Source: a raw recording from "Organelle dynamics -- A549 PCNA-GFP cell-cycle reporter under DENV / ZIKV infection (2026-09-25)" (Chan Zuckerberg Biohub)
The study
Live A549 human lung adenocarcinoma cells, endogenously tagged with PCNA-GFP (a cell-cycle reporter that marks DNA replication foci in S phase), were left uninfected or infected with dengue or Zika virus at MOI 5 and filmed in 3D on the mantis label-free and light-sheet microscope. Seeding was 70,000 cells per well.

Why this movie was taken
It is one of 33 fields of the dengue well (C3), in a collection that also has 33 uninfected (C2) and 33 Zika (C4) fields for comparison; nobody chose it for what it shows. Left panel: PCNA fluorescence (white), a projection that may not span the cells' whole depth, reduced in size, gamma 0.55, fixed contrast; the brightest parts can saturate. Right panel: label-free phase of the same field, one plane. 91 frames, 30 min apart, 3 to 48 h after infection; 0.227 µm per pixel. Virus was added before filming began. No channel reports which cells are infected. Bleaching, drift and focus are uncorrected. Fields of one well can overlap, so they are not independent replicates.

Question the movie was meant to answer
How do PCNA signal and pattern, cell division, and cell shape and number behave over time in a dengue-exposed culture, if they change at all?

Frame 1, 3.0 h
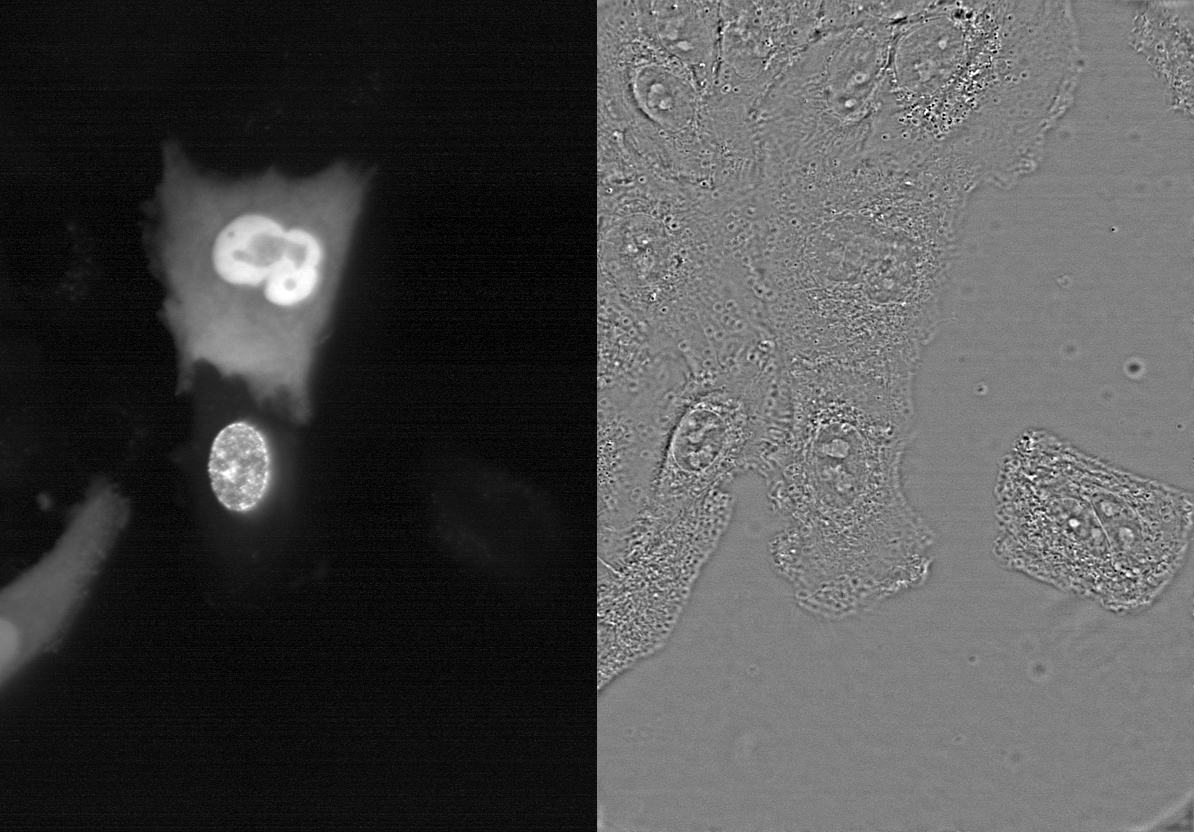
These A549 lung epithelial cells carry GFP on PCNA, the sliding clamp that encircles DNA and holds polymerase at the replication fork. In G1 and G2, PCNA is mostly diffuse in the nucleus. In S phase it gathers at clusters of active forks, in a pattern that shifts as early- and then late-replicating chromatin is copied. Dengue, an RNA virus, is known to replicate on ER-derived membranes in the cytoplasm, so any effect on PCNA would be indirect, through the host cell cycle, stress or death. At 3 h, entry and first translation are probably under way, but nothing here shows which cells are infected.

One cell is clearly copying its DNA: its oval nucleus is filled with PCNA foci, many lining the nuclear rim and internal patches, which suggests mid S phase. Its neighbour has diffuse PCNA excluded from nucleoli, consistent with G1 or G2, although saturation could hide foci. That neighbour's lobed or multiple nuclei and strong cytoplasmic signal suggest abnormal ploidy and unusually high reporter levels. Phase shows many more cells that have little or no detectable PCNA, so the reporter samples only a few. The cells are flat, spread and attached at the edge of a sheet beside open substrate, with no rounding or obvious damage.

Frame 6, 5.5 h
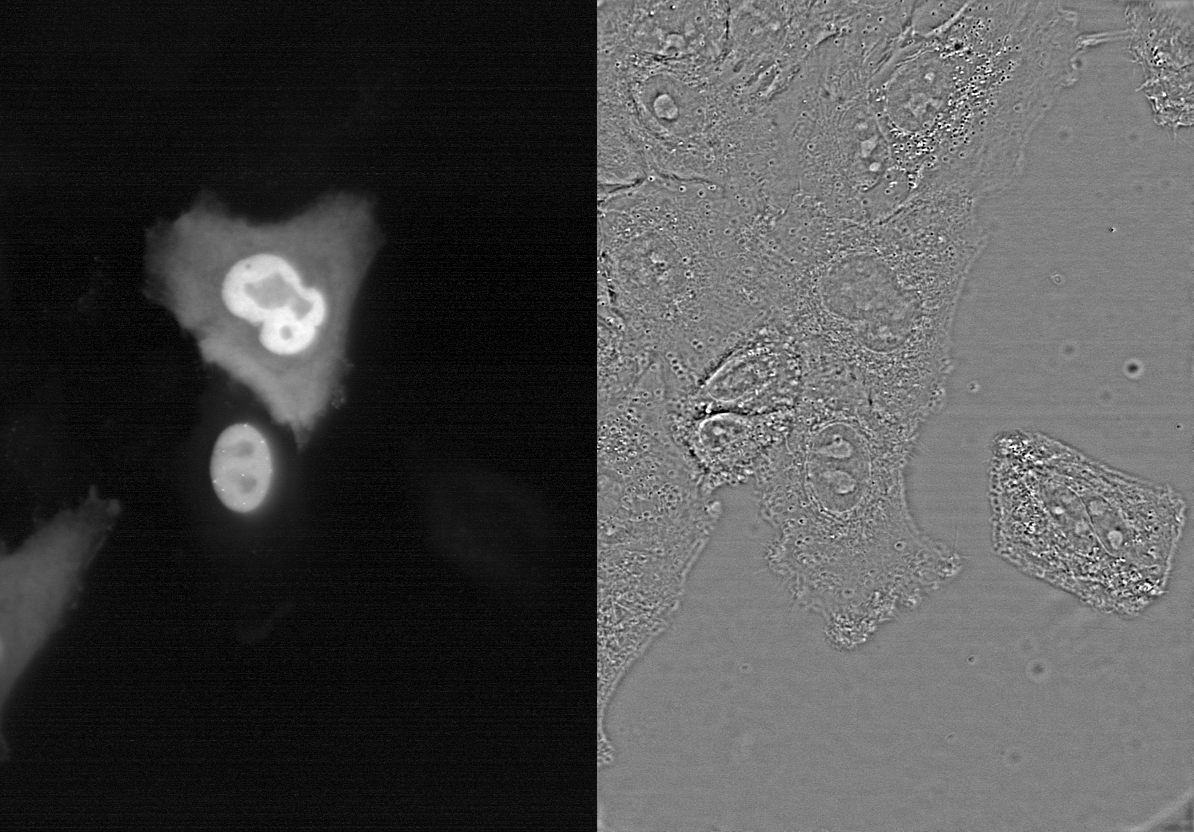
The PCNA-bright cell with replication foci is finishing S phase and entering G2. Its fine foci gather into fewer, larger, brighter ones by 4.5 to 5.0 h, the pattern known from late-replicating heterochromatin. By 5.5 h PCNA is nearly uniform around two dark nucleoli, with only a few tiny foci left, mostly near the nuclear rim. ATAD5-containing complexes are known to unload PCNA once synthesis ends, and the clamp then returns to the soluble nuclear pool. That orderly sequence argues against an abrupt replication block.

Its neighbour, which has no detectable PCNA, divides: it rounds up by 4.0 h, is spherical at 4.5 h, and at 5.0 h is two blebbing daughters, which are flattening by 5.5 h. Blebbing here probably reflects cortical contraction during mitotic exit rather than death.

The lobed cell stays free of foci, still fitting G1 or G2, while its margin retracts and reshapes. Replication and division can thus proceed in this exposed culture, but these cells' infection status is unknown.

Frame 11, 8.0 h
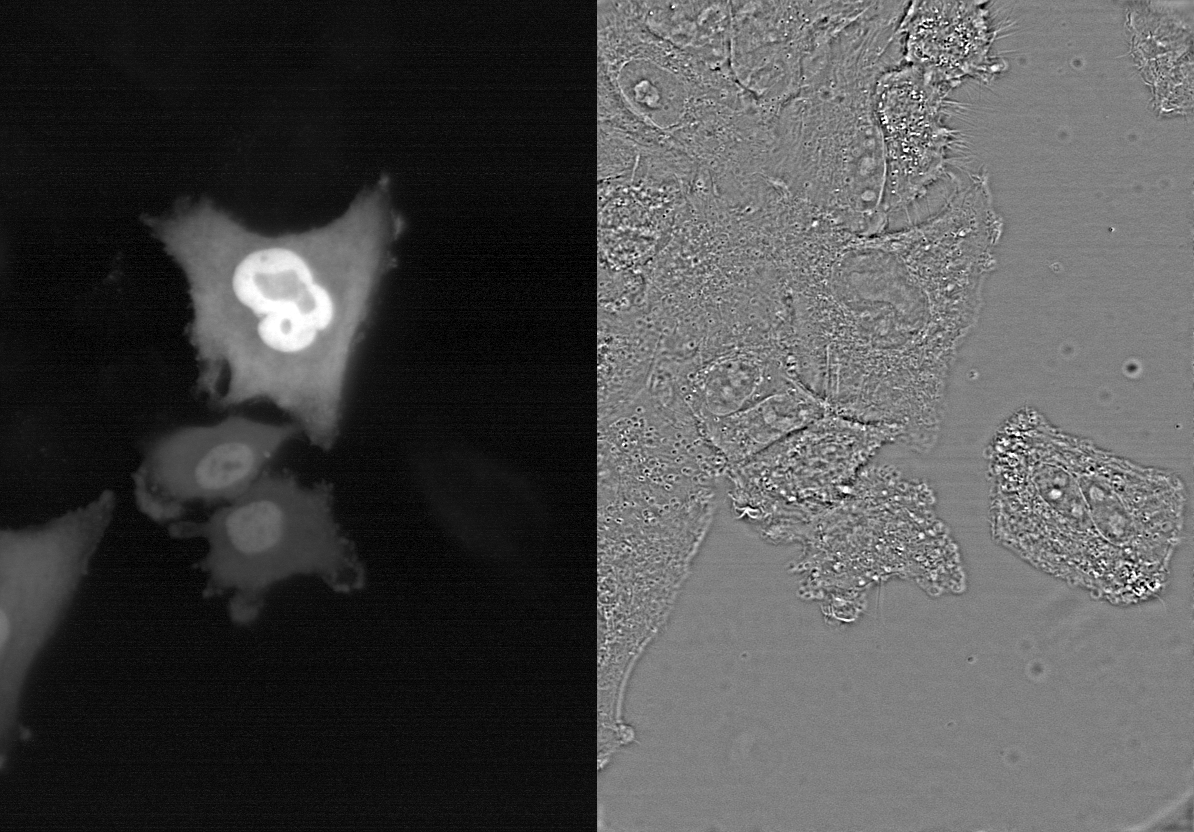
The cell that was finishing S phase has now passed through G2 and divided. Its last few PCNA foci are gone by 6.5 h, and the nucleus is intact at 7.0 h. By 7.5 h the cell is a sphere anchored by retraction fibres, with PCNA even throughout: the nuclear envelope has broken down, releasing the soluble clamp into the whole cell, so the dimming is mostly dilution. By 8.0 h two daughters are already spreading, with PCNA moderately enriched in their re-formed nuclei. Much remains cytoplasmic, probably because nuclear import is incomplete.

Only about an hour separates the last foci from envelope breakdown, a short G2 that gives no sign of checkpoint arrest. A neighbour with little PCNA signal also rounds up at 7.0 h and becomes blebbing daughters at 7.5 h; a granular cell at the sheet edge contracts at 7.5 h and probably divides by 8.0 h.

The lobed cell still has no foci or envelope breakdown. So division continues in this dengue-exposed field, whoever is infected.

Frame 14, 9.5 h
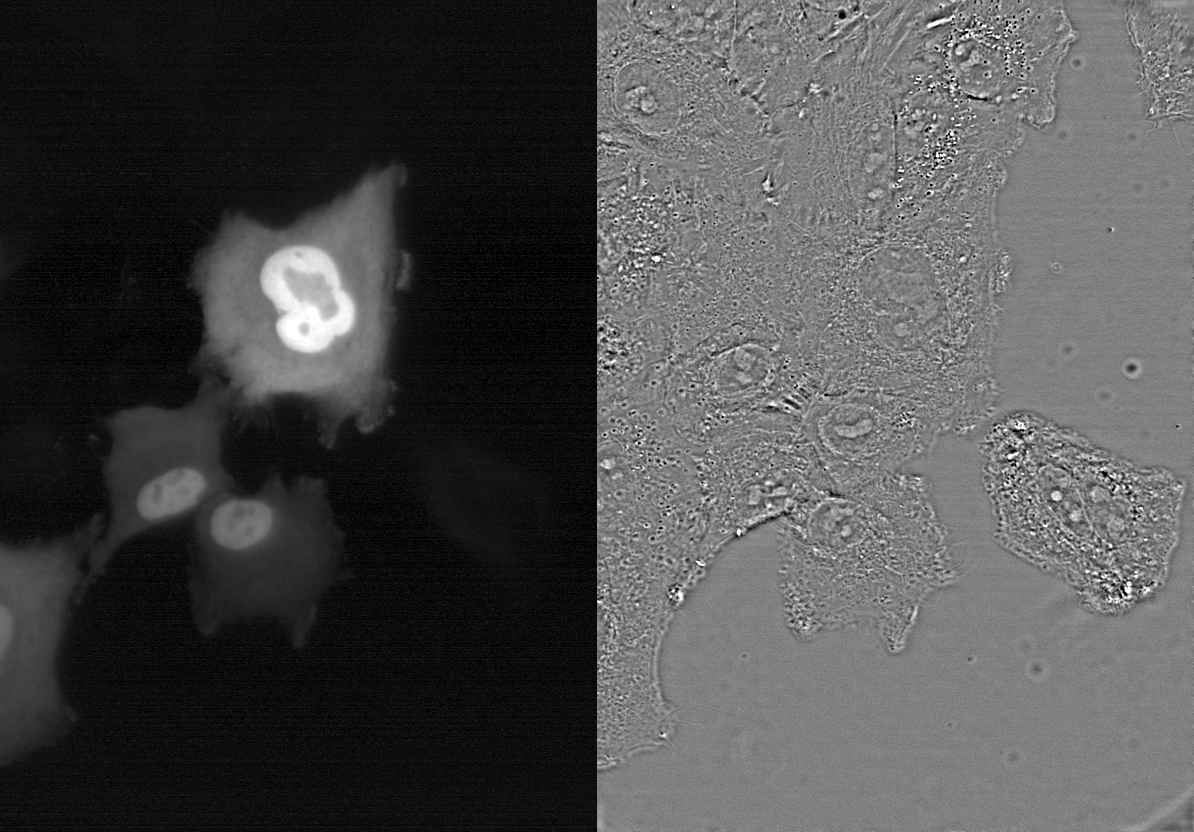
The two PCNA-labelled daughters are settling into G1. Their rebuilt nuclei keep concentrating the clamp, brightening between 8.0 and 9.0 h while the cytoplasm dims; import probably drives this, though flattening also thins the cytoplasm. PCNA-poor nucleoli become crisp in both nuclei, including the one that looked nearly uniform at 8.0 h, consistent with nucleoli reassembling after mitosis. Neither nucleus has foci, as expected before the next S phase.

The daughters also re-adhere. Their edge blebs and ruffles mostly disappear by 9.0 h, and one stretches between the lobed cell and the cell on its other side, helping turn a ragged gap into a smooth concave sheet margin, probably under tension.

The PCNA-poor daughters flatten too, showing clear nuclei and nucleoli. The granular edge cell's region respreads as two bodies, supporting the earlier guess that it divided.

The lobed cell draws in one corner but stays free of foci. Recovery from mitosis therefore looks normal here, and no cell is visibly dying.

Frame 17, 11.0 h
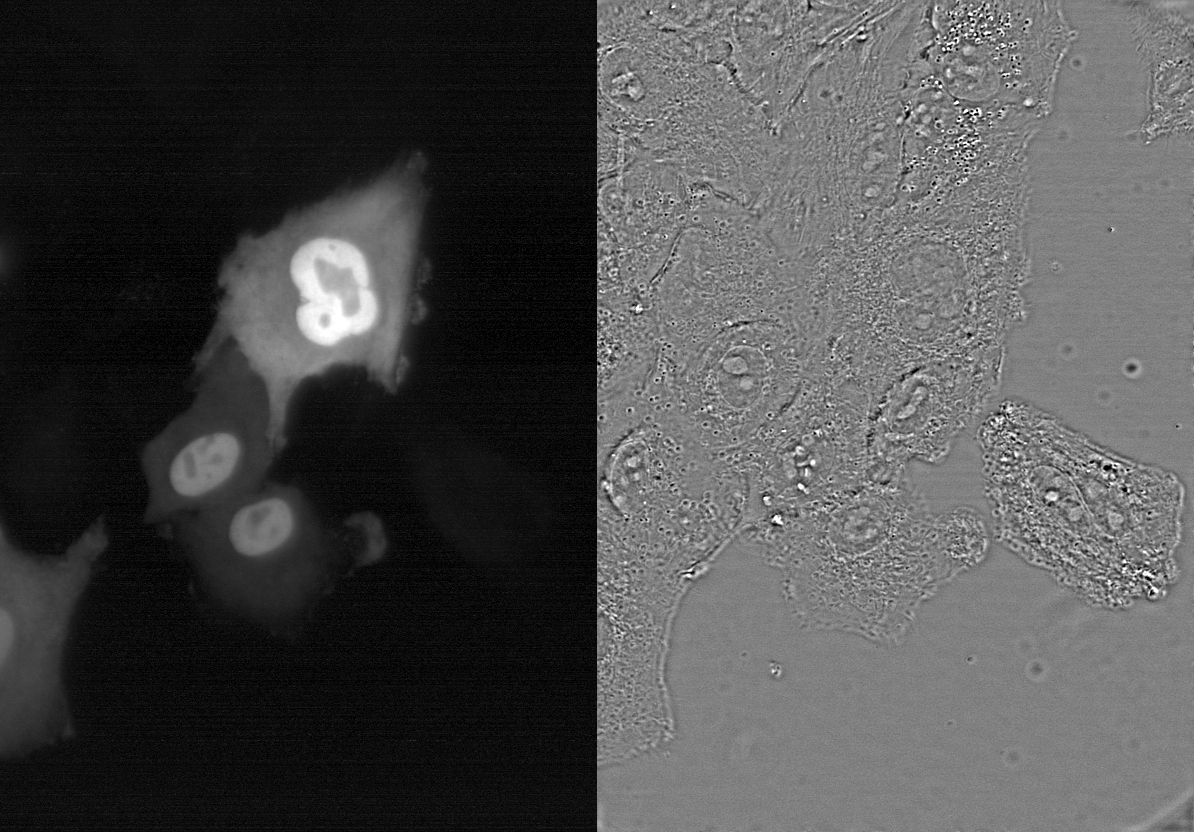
The sheet is now mainly migrating and rearranging while the PCNA-labelled daughters continue through G1. Their nuclei stay free of foci, with sharp nucleoli, so neither shows S-phase entry. One nucleus broadens clearly and the other slightly, which fits the growth expected from nuclear import and chromatin decondensation, although flattening could also contribute.

The lobed cell and the sheet edge advance onto open substrate while fixed debris stays put, so this is cell movement, not stage drift. As it moves, the lobed cell draws its rear into a tapered process. Two PCNA-poor neighbours, possibly sisters, move apart: straight fibres stretch between them at 10.0 h and are gone by 10.5 h, and one labelled daughter moves into the gap. That daughter also loses its thin contact with the labelled cell behind it. Its sister forms a rounded, club-like protrusion toward the isolated edge cell by 11.0 h, probably exploratory.

The lobed nucleus still has no visible foci. Nothing here looks like a virus-induced shape change or death.

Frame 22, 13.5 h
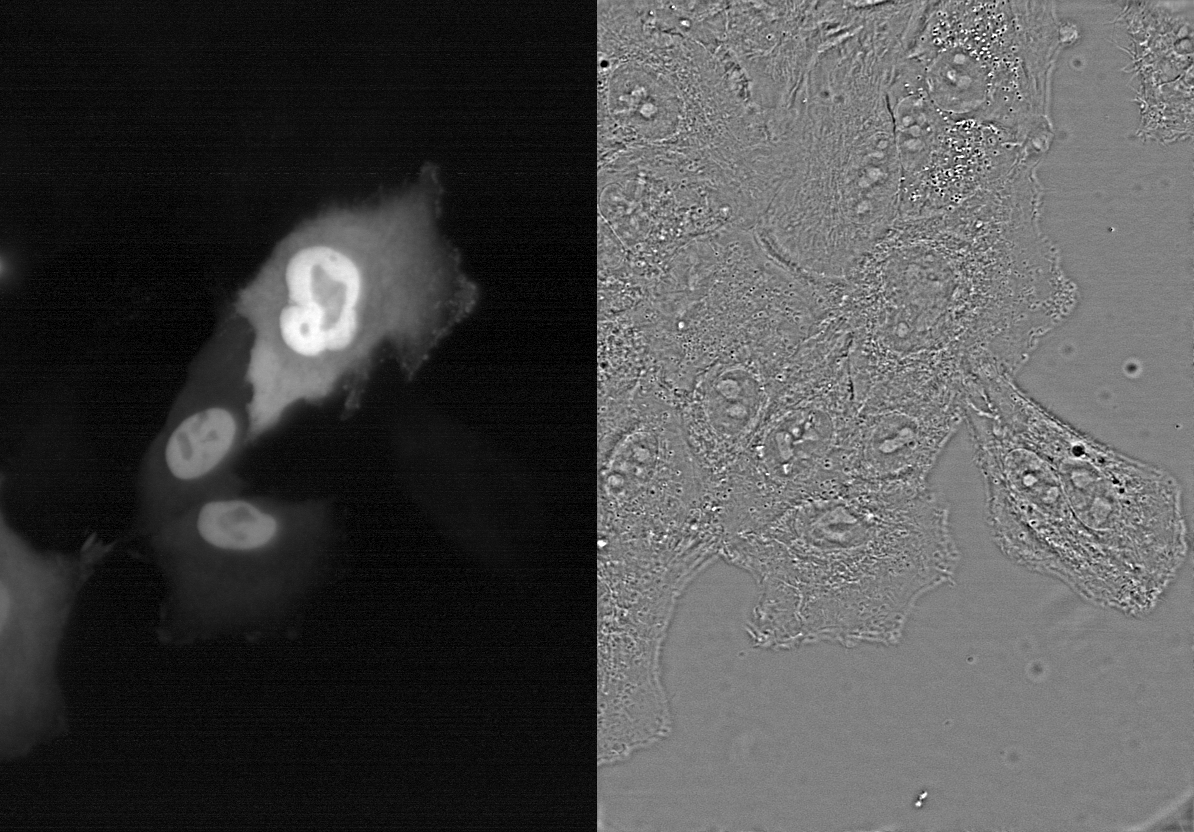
The sheet keeps spreading onto open substrate, and the lobed cell now looks clearly polarised. It draws in its tapered rear process by 12.0 h, then pushes a broad, thin lamella past the sheet edge by 13.0 to 13.5 h. Its cytoplasmic PCNA signal is dimmer there and brighter toward the narrowing rear, probably reflecting cell thickness rather than redistributed PCNA. Actin-driven protrusion and rear contraction would explain this, though neither is labelled.

The upper labelled daughter stretches along the lobed cell's retreating flank. Its sister withdraws the club-like protrusion by 12.0 h, supporting a transient, exploratory role, and its nucleus turns and elongates as the cell reshapes. About 5.5 h after division, both nuclei still lack foci and keep clear nucleoli, consistent with continuing G1.

The isolated edge cell extends a tapered end that reaches the sheet by about 12.5 h and remains there. Two nuclei lie close together within its outline, so it may be binucleate or a closely apposed pair. No cell is visibly dying.

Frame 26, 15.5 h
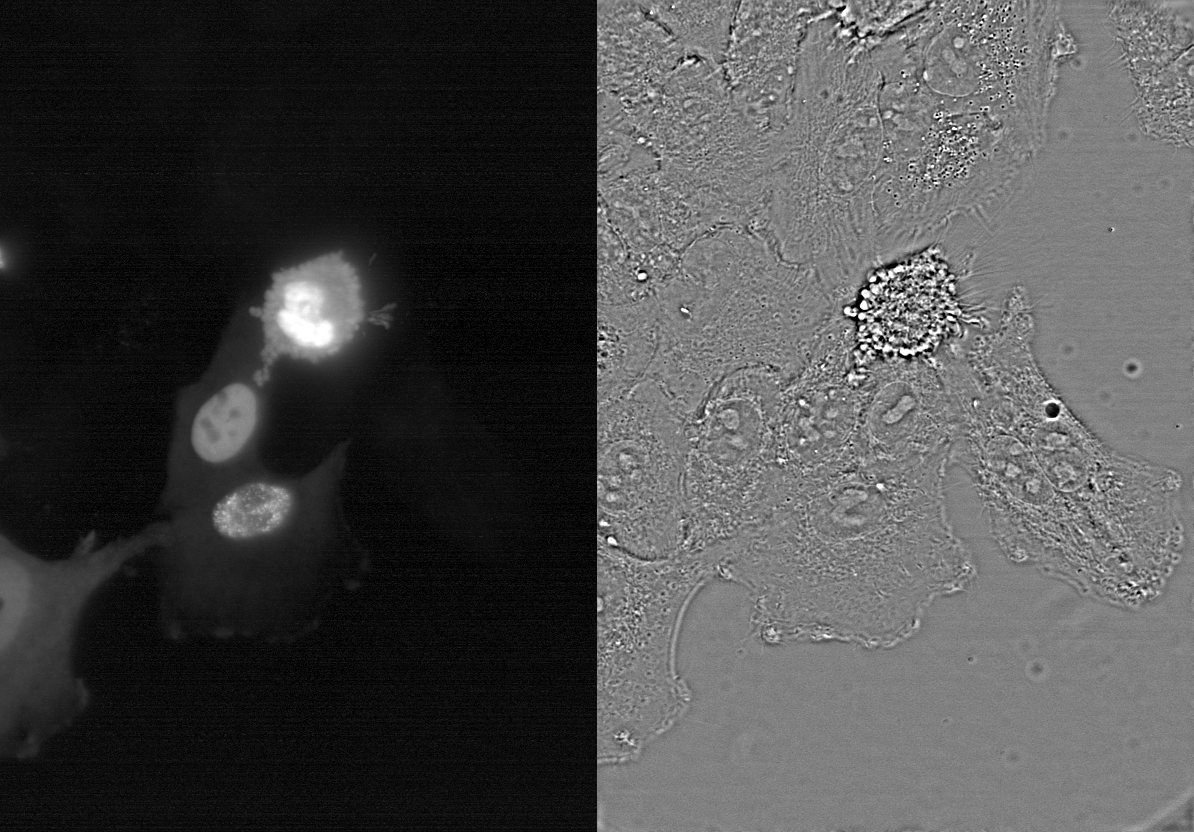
The lobed cell has collapsed and is probably dying by apoptosis. It is still spread at 15.0 h, its left margin only slightly more ragged. By 15.5 h it is a compact, heavily blebbed body with torn-looking adhesion remnants, so the collapse took less than 30 min. The contracting cortex fits caspase-driven actomyosin activity. Mitosis is less likely, because PCNA stays in bright, condensed nuclear clumps rather than spreading evenly as it did in the dividing cell at 7.5 h. With its abnormal nucleus and high reporter level, it could be dying from stress unrelated to dengue. The isolated edge cell is already extending a tip into the vacated space.

Meanwhile, the lower labelled daughter enters S phase: its nucleus lacks foci at 15.0 h but is filled with many fine ones at 15.5 h, consistent with early replication about 7.5 h after division. Its sister remains diffuse, so G1 length differs even between sisters.

Deeper in the sheet, one PCNA-poor cell is a rounded body at 14.5 h. Another contracts on retraction fibres at 14.5 to 15.0 h, shows a faint central band at 15.0 h, and is flat again by 15.5 h. Mitosis fits this brief rounding, though daughters are hard to separate.

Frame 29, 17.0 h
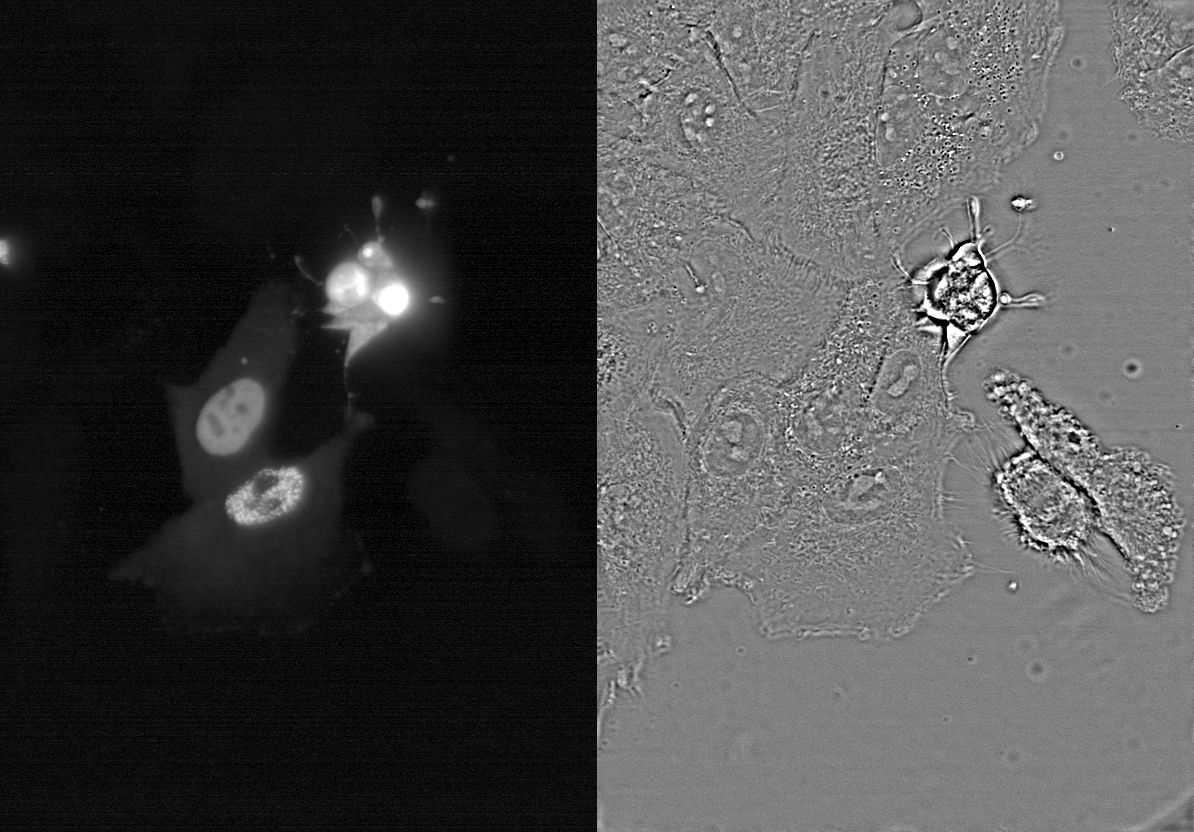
The lobed cell is now being dismantled, which strengthens the case for apoptosis. By 16.0 h its PCNA lies in a hollow sphere and a dense ball; by 16.5 h beaded processes and loose fragments surround it, and by 17.0 h only a small cluster with thin tethers remains. The retained PCNA argues against early lysis. Infection cannot be inferred from this.

The lower daughter continues S phase: its foci grow brighter and denser while avoiding nucleolar regions, as more forks load clamp. Its sister stays diffuse about 9 h after division.

The isolated edge "cell" proves to be an apposed pair: a seam shows at 16.0 h, and at 16.5 h one member is a sphere on retraction fibres with faint, even PCNA, probably mitotic. At 17.0 h two contracted, blebbing bodies could be its daughters, or one could be its partner.

By 17.0 h the labelled cell at the lower sheet margin has abruptly withdrawn its long process and left view, its fate unknown.

